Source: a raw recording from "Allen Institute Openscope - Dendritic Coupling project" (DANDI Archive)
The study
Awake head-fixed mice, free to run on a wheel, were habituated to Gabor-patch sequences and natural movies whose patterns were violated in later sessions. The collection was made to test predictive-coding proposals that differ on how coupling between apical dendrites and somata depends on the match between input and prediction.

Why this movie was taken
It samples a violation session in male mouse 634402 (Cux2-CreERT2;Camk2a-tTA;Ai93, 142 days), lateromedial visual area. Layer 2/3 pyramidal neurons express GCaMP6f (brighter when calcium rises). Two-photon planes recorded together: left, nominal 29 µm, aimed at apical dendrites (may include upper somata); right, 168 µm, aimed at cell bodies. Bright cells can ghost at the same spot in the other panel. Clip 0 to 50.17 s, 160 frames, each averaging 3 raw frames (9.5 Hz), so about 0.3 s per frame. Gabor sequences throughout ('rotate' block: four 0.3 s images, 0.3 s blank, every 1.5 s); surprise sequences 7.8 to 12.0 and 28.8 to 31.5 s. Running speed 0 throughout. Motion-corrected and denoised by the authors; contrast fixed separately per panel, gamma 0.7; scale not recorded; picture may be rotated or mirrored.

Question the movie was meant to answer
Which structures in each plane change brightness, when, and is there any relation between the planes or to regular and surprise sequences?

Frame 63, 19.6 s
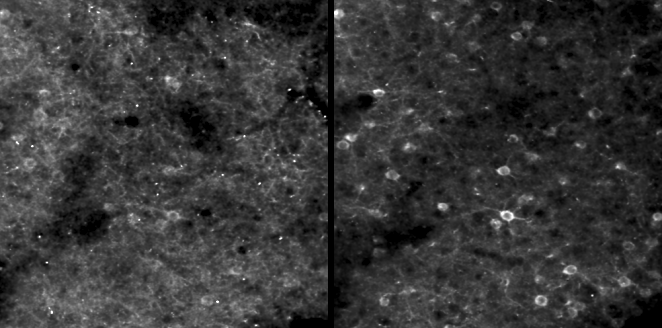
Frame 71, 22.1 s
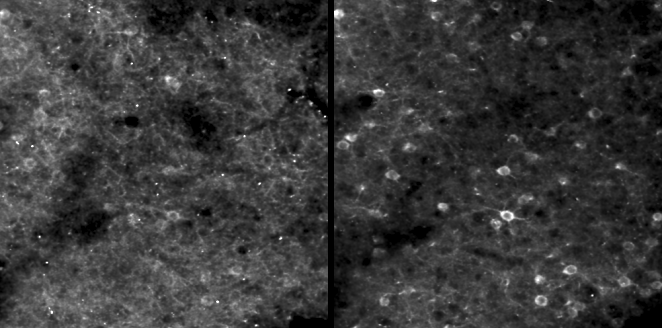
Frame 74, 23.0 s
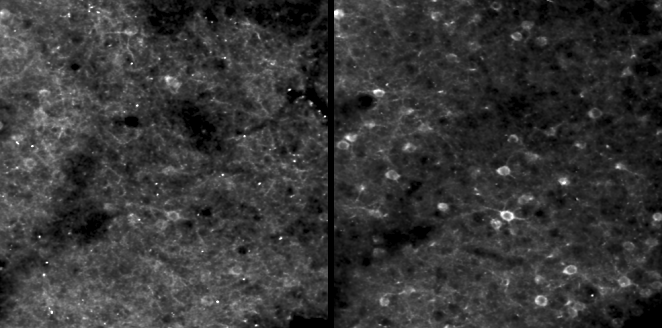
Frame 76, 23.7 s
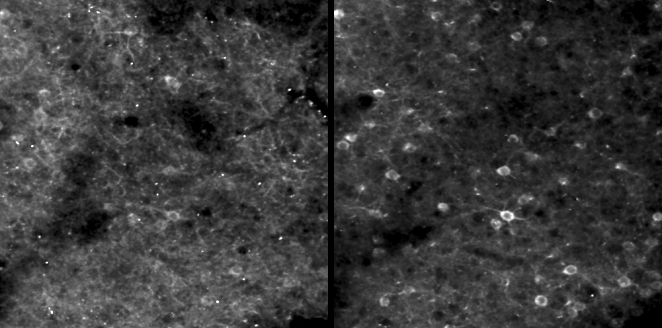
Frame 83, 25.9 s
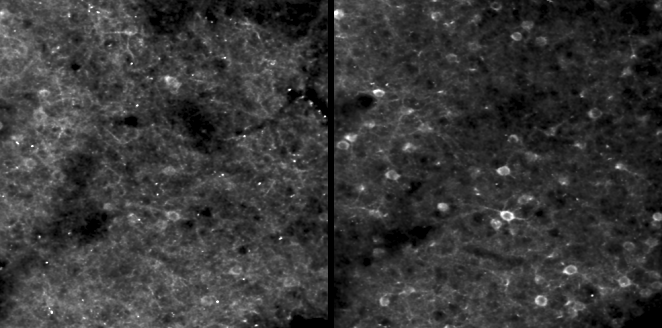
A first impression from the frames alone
A cross-depth dendrite also lights near sequence start, which could explain its coincidences with the nearby soma. This group relights by 31.9 to 32.2 s, then at 33.4, 37.9 and 49.9 s. The inferred sequence starts are 31.8, 33.3, 37.8 and 49.8 s. The weak event at 24.6 s follows a start at 24.3 s; the 17.7 s event falls late in its sequence. The often-firing soma prefers the same phase, so their joint events at 33.4 and 37.9 s may reflect two structures driven by the same image, without one owning the other. The four strong events at this phase all come after the second surprise block, but so few events cannot show a change in timing. Signals at both depths would then be stimulus-driven calcium along one dendrite.

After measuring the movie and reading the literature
Dendrite and nearby cell share timing, not identity
A branch deep in the cortex and branches near the surface light up together like parts of one dendritic tree, often just as a picture sequence starts, and its two clear coincidences with a nearby cell body are no more than chance predicts; in a recording 37 days earlier the same tree lit strongly once while that cell stayed dark.

What is not shown comes first. Six events in 50 s cannot establish that the dendrite is driven by the images. Its onsets favour sequence start (p 0.027), but this falls to 0.11 when one slow onset is scored a frame later and 0.08 without one event that follows another by a single sequence; adding a weak event at 48.6 s strengthens it to 0.010. The phase was chosen after looking, and the one event seen in another recording began half a second into its sequence. I put real locking at 0.6.

The structure itself is solid. A slanted profile in the cell-body plane and two displaced surface points flash together in five of six events, with correlations of 0.91 and 0.93; the weak event at 24.6 s is deep only. A map of correlated pixels shows a forked surface branch. Leakage between panels would appear at the same spot, and does so only faintly. Averaging three raw frames blurs timing by 0.3 s but cannot produce a preferred phase; the authors' denoising could shift an onset, which I could not check.

Thirty-seven days earlier the same deep piece and surface branches, at registered positions, light in one event with correlations of 0.94 to 0.97. Image patches confirm that the profile and the nearby cell are the same ones (0.91 and 0.96). There the cell is dark during the tree's event, and the tree is dark, or only fading, in the cell's three. In the main movie the cell shows little or nothing in four of six tree events, and the tree little or nothing in eight cell events. The cell is very unlikely to own the tree, though this rests on one tree and one cell.

Their two joint sequences of 34 equal the 1.8 expected by chance, at every threshold tried. The residual correlation after removing the sequence-locked mean is 0.20 to 0.24; one shift test called it significant (p 0.047), the sequence shuffles did not (0.07, 0.12). It vanishes without those two sequences, while the tree's two depths keep 0.9. The reader's warning against pairing them is thus borne out.

The cell does lock, at 0.23 s after sequence start here (ten onsets) and at 1.09 s the day before (eleven), as it would if particular images drove it; that cause is untested. Nothing can be said about surprise.

Tuft branches of one neuron firing together is established in layer 5 (PMC6974354), and sequence-aligned responses in separate compartments are published (PMC10860604). I found no paper on this dataset. What remains is one well-documented example showing how shared timing can mimic a dendrite-soma pair.

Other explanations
1. Soma owns the tree with partial coupling. For: 2 joint cycles, residual r 0.20-0.24 (p 0.07-0.12; 0.047 by one shift test). Against: 4 of 6 tree events with little or no soma signal, 8 soma events without the tree, and clean dissociation both ways on day 105. Likelihood 0.05.
2. Panel crosstalk. Against: ghosts sit at the same spot; the puncta are displaced 57-72 px and brighter. Reverse leakage exists but is weak (about +10% at (553,177)). Likelihood 0.02.
3. Movement, or processing. No motion is seen in the field and running is 0. Averaging three raw frames blurs onset by about 0.3 s but cannot create a phase (frame starts are uniform over the cycle, R=0.01). The authors' denoising could smear events over frames or make an onset look early; untestable without raw data, but it would not make matching displaced footprints in two planes on two days. Likelihood 0.03.
4. Spontaneous tree events, phase by chance: 0.4. Not excluded.
5. Pair-specific coupling beyond the stimulus: residual carried by two cycles, absent at P1/P2 and on day 105; an unrelated soma (377,213) reaches residual r 0.62 from one shared event. Likelihood 0.07.
6. Effect of the second surprise block: untestable with four strong events.

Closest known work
Nearest, PMC6974354 (opened at passages): V1 layer 5, soma, trunk and tuft imaged semi-simultaneously 170 um apart. Same: sibling tuft branches r=0.92, trunk-tuft r=0.92, example branch of another neuron about 0.13. Differs: layer 5, V1, reconstructed cells, no Gabor sequences. Left as new: one layer 2/3-line example in LM, recognised again after 37 days, with the false soma pairing ruled out.
PMC10860604 (opened at passages): Gabor A-B-C-D-G sequences, L2/3 and L5, sequence-aligned mean responses; image locations redrawn between sessions. Differs: V1, single planes, no within-neuron pairs.
PMC10192216 (opened at passages): its dataset descriptor; tracks dendritic ROIs over days and says segments may belong to one neuron. Differs: one plane.
PMC7001879 (not opened, abstract only): tuft-wide events in layer 1 of barrel cortex.
PMC5519560 (not opened, abstract only): visually driven neuropil and noise correlations.

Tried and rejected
Puncta first guessed at (262,190) and (274,199): r 0.10 and 0.02 with the deep profile, rejected.
Soma (377,213) as parent: one event at 33.1-33.8 s only, starting a frame before the tree. Deep structure (610,97): shares only 31.9 s.
rec_15984074: the automatic search landed on another soma at (620,174) and on the soma ghost; replaced by the fixed footprint, which showed no event.
A patch match to day 105 in a check used a wrong shift sign; corrected in a check.
Scattered left-panel sites at (49,170) and (62,150) correlate with the tree (0.79, 0.65) in the main movie; (49,170) does not on day 105 (-0.06), so they are not counted as branches.

